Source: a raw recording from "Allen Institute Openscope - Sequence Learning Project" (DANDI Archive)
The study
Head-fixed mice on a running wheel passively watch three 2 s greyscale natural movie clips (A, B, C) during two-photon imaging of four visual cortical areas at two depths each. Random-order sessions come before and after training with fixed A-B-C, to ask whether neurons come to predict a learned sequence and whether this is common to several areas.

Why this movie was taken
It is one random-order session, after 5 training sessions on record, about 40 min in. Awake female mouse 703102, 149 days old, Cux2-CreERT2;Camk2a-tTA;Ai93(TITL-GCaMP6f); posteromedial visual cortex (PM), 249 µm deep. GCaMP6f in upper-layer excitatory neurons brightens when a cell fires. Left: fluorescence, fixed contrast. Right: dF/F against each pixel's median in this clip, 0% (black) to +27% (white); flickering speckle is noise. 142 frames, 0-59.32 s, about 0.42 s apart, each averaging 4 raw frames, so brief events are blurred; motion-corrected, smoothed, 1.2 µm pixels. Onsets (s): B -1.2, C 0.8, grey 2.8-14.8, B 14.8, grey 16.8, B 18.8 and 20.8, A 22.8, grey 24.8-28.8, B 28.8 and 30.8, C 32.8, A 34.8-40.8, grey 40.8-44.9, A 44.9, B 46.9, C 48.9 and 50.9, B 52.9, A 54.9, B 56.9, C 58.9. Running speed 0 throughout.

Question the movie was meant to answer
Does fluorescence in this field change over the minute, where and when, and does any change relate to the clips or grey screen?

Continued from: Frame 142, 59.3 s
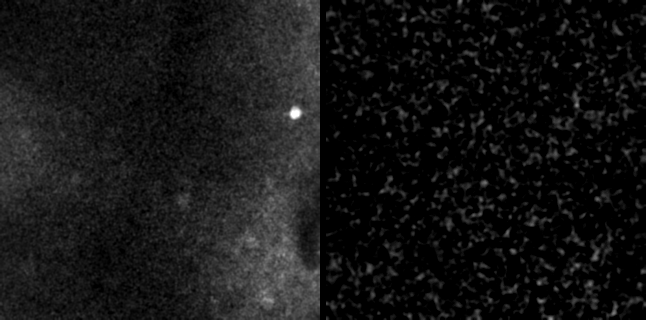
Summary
Upper-layer excitatory neurons in PM fire sparsely. Spikes admit calcium, GCaMP6f brightens, and the signal fades as calcium is cleared. At 0.0 s no soma was clearly active. Several cells then fired briefly in the opening B and C, at 0.4-2.9 s. One neuron fired in separate bouts during grey: from about 3.8 s with renewed bursts at 5.5, 7.2 and 10.1 s and a tail still strong at 12.6 s, and once more from 25.7 s. Most other events were single brief bursts. The richest turnover came during two consecutive clip Bs: small groups switched on between 18.9 and 20.6 s, and three somata fired almost together at 21.5 s, then decayed at different rates. These three fired again later, separately: one at 30.7 and 34.1 s, one at 31.6 s, one at 33.7 and 49.2 s. A soma beside the vessel fired from 28.6 s, peaking at 29.0 s. A lower-field soma fired at 0.4, 2.1, 48.4 and 50.1 s. A diffuse rise at 57.6 s, probably neuropil, faded, leaving no clearly active soma at 59.3 s. With the mouse stationary, running cannot explain these changes.

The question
Partly. Fluorescence clearly changes: local, soma-sized transients of about 20-70% appear at different places and times, as at 12.6, 21.5, 29.0 and 34.1 s, against quiet frames at 0.0 and 59.3 s. The clearest clip relation is diffuse: 0.5-1.5 s after onset, field fluorescence is above its slow trend in all nine Bs, by about 1% on average, and it dips in A. Another recording from this mouse the day before shows the same, so B-driven neuropil is likely, although grey brings rises of similar size. Somata are less reliable. One trio cell fired clearly in two Bs at 0.7-1.1 s and weakly in two more, and in no other stimulus; the lower-field soma fired about 1.5 s into two of nine Bs and 1.2-1.3 s into two Cs; another cell fired only in two of six As. These were picked afterwards, and somatic events overall were not clearly more frequent in B than chance. Weak responses may also be missed: in this mouse line, population imaging detects only a minority of one- or two-spike events (PMC8060029). The longest bouts occurred in grey, yet the first neuron stayed silent in the greys from 16.8 and 40.8 s. Sequence prediction is untested.

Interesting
1. The first neuron's grey bouts (from 3.8, 9.7 and 25.7 s) could reflect internal state, or release from suppression by clips. A point near the vessel, about half a soma wide, also flares almost only in grey (5.5, 10.9, 13.9, 26.9, 43.8 s). That each is one repeatedly active structure is fairly sure; the cause is not. Pupil and facial recordings, with many grey periods, could separate these.

2. The diffuse patch beside that neuron brightened with it but usually faded sooner. This could be its own dendrite, with faster calcium clearance, or co-active neuropil. Coupling is fairly sure, identity is not. Sparse labelling, a volumetric scan, or stimulating that cell alone would test it.

3. The three somata at 21.5 s began within about one frame, but later fired apart, two of them 0.4 s from each other in C at 33.7-34.1 s. Shared input with variable strength is possible, as is chance. Faster imaging over the whole session, compared with shuffled event times, would show whether the group recurs and which members follow B.

